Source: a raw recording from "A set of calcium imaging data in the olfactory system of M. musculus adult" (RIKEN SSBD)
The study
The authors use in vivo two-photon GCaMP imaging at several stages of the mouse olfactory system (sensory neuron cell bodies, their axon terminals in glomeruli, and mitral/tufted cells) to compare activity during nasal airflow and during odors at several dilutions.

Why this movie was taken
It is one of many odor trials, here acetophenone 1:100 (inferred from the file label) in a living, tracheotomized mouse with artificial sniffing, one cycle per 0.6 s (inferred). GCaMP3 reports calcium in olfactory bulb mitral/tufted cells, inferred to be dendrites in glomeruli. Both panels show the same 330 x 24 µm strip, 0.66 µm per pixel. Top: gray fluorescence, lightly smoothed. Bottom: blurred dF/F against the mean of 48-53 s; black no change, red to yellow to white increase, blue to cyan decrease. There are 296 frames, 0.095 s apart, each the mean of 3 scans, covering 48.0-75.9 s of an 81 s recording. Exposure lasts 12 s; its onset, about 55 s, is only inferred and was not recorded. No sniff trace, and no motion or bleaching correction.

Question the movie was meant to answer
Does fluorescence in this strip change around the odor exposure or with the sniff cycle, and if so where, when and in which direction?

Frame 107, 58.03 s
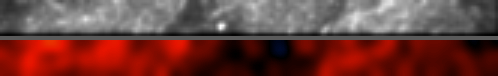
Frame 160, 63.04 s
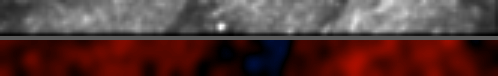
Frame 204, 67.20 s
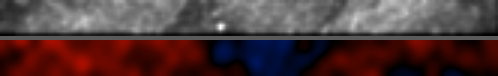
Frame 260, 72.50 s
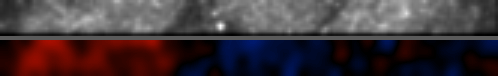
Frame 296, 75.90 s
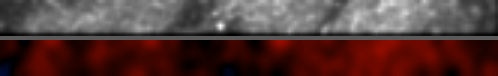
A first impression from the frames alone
One glomerulus gains calcium at odor offset while its neighbours collapse or undershoot. Frames: at 67.86-69.47 s the first glomerulus is clearly raised, the middle one is below its pre-odor mean, and the brightest has fallen to or below its mean. The notes measure 27% in the first at 68.14 s, its highest since about 59.7 s, and it is still strong at 70.32-71.08 s. The kymograph shows the brightest losing its drive within about one sniff near 67.1-67.6 s. Inference: lingering odorant could explain a slow tail but not easily a new increase, so release from inhibition by a neighbouring or more distant glomerulus, an off response in sensory neurons, or cells escaping adaptation as concentration falls are candidates. According to the notes, a clear rise recurs in two of three repeats.

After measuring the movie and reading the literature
Odor offset excites one patch within a glomerulus
When a 12-second odor appears to end, one of three neighboring smell-processing units in a mouse brain brightens briefly in three of four trials while the other two fall, and in two of the four a small patch at its edge keeps flashing with each artificial sniff for several more seconds.

Mechanism could not be tested: no valve, odor, sniff or sensory-input record came with these files, and no blank or other odor was offered. What follows is one field seen in four trials.

All three glomeruli respond to acetophenone. About 12 s later they part ways. In 4 of 4 trials the third glomerulus collapses and it and the middle one go below baseline while the first stays above. In 3 of 4 the first also brightens anew, above every matched step in its own trial, though narrowly in two; in the fourth it was already high and merely persists. In the main movie this glomerulus-wide increase lasts about one sniff. The first reader saw a real event but overestimated how much of the glomerulus stays newly raised.

The sustained part is mostly a patch about 26 um wide at the strip's upper edge. Unremarkable during the odor, it steps up by about 30 percentage points of linearised fluorescence and pulses with each sniff at more than twice its former amplitude, decaying over about 7 s. It appears in 2 of 4 trials. Among all windows, times and glomeruli it is the largest local step in both. In-plane motion does not explain it, but it covers perhaps two recorded rows at the edge, z movement is unmeasured, and the two trials without it have a slightly different field. Whether it is one cell, a dendrite bundle or another process is unknown.

The favored account is an offset response in which adapted dendrites recover and follow remaining nasal input. Evidence on cause is mixed. The patch keeps odor-like sniff timing until about 71 s and then a shorter lag while staying strong, which fits lingering odor at first; but a trial without the patch shows the same change of timing, so timing does not prove altered gain. The order of the first glomerulus's rise and the third's fall varies between trials, from 1.2 s before to 0.6 s after, so release from inhibition is neither supported nor excluded.

Offset responses and post-odor suppression in mouse mitral/tufted glomeruli are known, nearest in PMC13066794, and offset cells around glomeruli in PMC3578271. The source paper was not available. The glomerulus-level result is a new case of a known kind. What is left as new is the sniff-locked patch within one glomerulus, resting on two trials, and a wider view of that glomerulus with recorded odor timing would settle it.

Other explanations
1. Lingering odorant with a non-monotonic response (less odor, more output from A): about 0.3. For: odor-like sniff lag until about 71 s in the 25 and 24 patch and in A of 21. Against: B drops within about two sniffs, and A in 24 already has an airflow-like lag at 68-71 s.
2. Release from inhibition by B, M or unseen glomeruli: about 0.2. The order of events does not decide. The largest single-sniff rise in A relative to B's fall is +0.6 s (25), -1.2 s (24), -0.3 s (21), +0.6 s (22). My earlier argument that A leads B was an effect of the 3-sniff average and is withdrawn.
3. OFF response already in sensory neurons: about 0.1; not testable. A patch in part of a glomerulus argues mildly against it.
(1-3 and the favored mechanism are shares given a real response and may coexist.)
4. Motion or focus: 0.05 for A, 0.1 for the patch. Z movement cannot be fully measured. Shift terms plus baseline explain 6% and 13% of A's change map. Patch excess correlated with y shift before offset at -0.29 and -0.48, but its whole earlier 1-99% range was -12 to 11 points versus 37 and 24 after.
5. Chance timing of A's brief rise: 0.1-0.15 in 24 or 21; under 0.03 for the patch.

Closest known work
PMC13066794 (opened in part), nearest. Same: GCaMP in mouse M/T glomerular dendrites, acetophenone among the odors, OFF responses and suppression lasting seconds, differing between glomeruli. Differs: glomeruli treated as pooled units of correlated sister cells; no sniff-locked offset signal in part of a glomerulus in the passages read; it stresses inverted ON and OFF patterns, whereas A is active in both. Left as new: only the sub-glomerular, sniff-locked patch (2 of 4 trials).

PMC3578271 (opened in part). Same: OFF responses in 3% of responding juxtaglomerular neurons and 2% of glomerular regions. Differs: no artificial-sniff phase in what I read. A juxtaglomerular cell could be the patch if labeled.

PMC8059884 (opened in part). Same: glutamate onto M/T dendrites varies, including slow returns after offset. Differs: slow tail, not a new rise.

PMC6397952 (opened in part). Same: some M/T cells signal concentration decrements. Differs: spikes, awake sniffs.

PMC3610170 (opened in part). Apparent offset responses can come from sniff bursts when awake; fixed artificial sniffing (inferred) makes this unlikely.

PMC5890244 (opened in part). Same: sister M/T cells differ. Differs: first sniff only.

PMC4219419 and PMC5719977 (no offset passage found): opened, not decisive.

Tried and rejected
Rejected as causes: color scaling, duplicate frames, in-plane drift. Rejected claims of my own: that A rises before B falls (a check contradicts it) and that the odor-to-airflow change in lag marks the patch specifically (a check shows it in trial 21). Rejected from the first reading: that the whole glomerulus stays newly raised for seconds; outside the patch the new rise is about one sniff in 25.

Processing. Frames average three scans, and the gray panel is smoothed and the dF/F blurred by 4 um. This cannot create a step that appears in only one place and two trials, but the blur spreads the patch into A and makes it look larger. The frame is enlarged, so the patch spans only about two recorded rows at the strip edge (inferred from the stated scale). Its location was chosen from the maps of this very movie; trial 24 is the only replication. Absence in 21 and 22 may be focal plane: baseline images correlate with 25 at 0.93 and 0.95, versus 0.99 for 24.

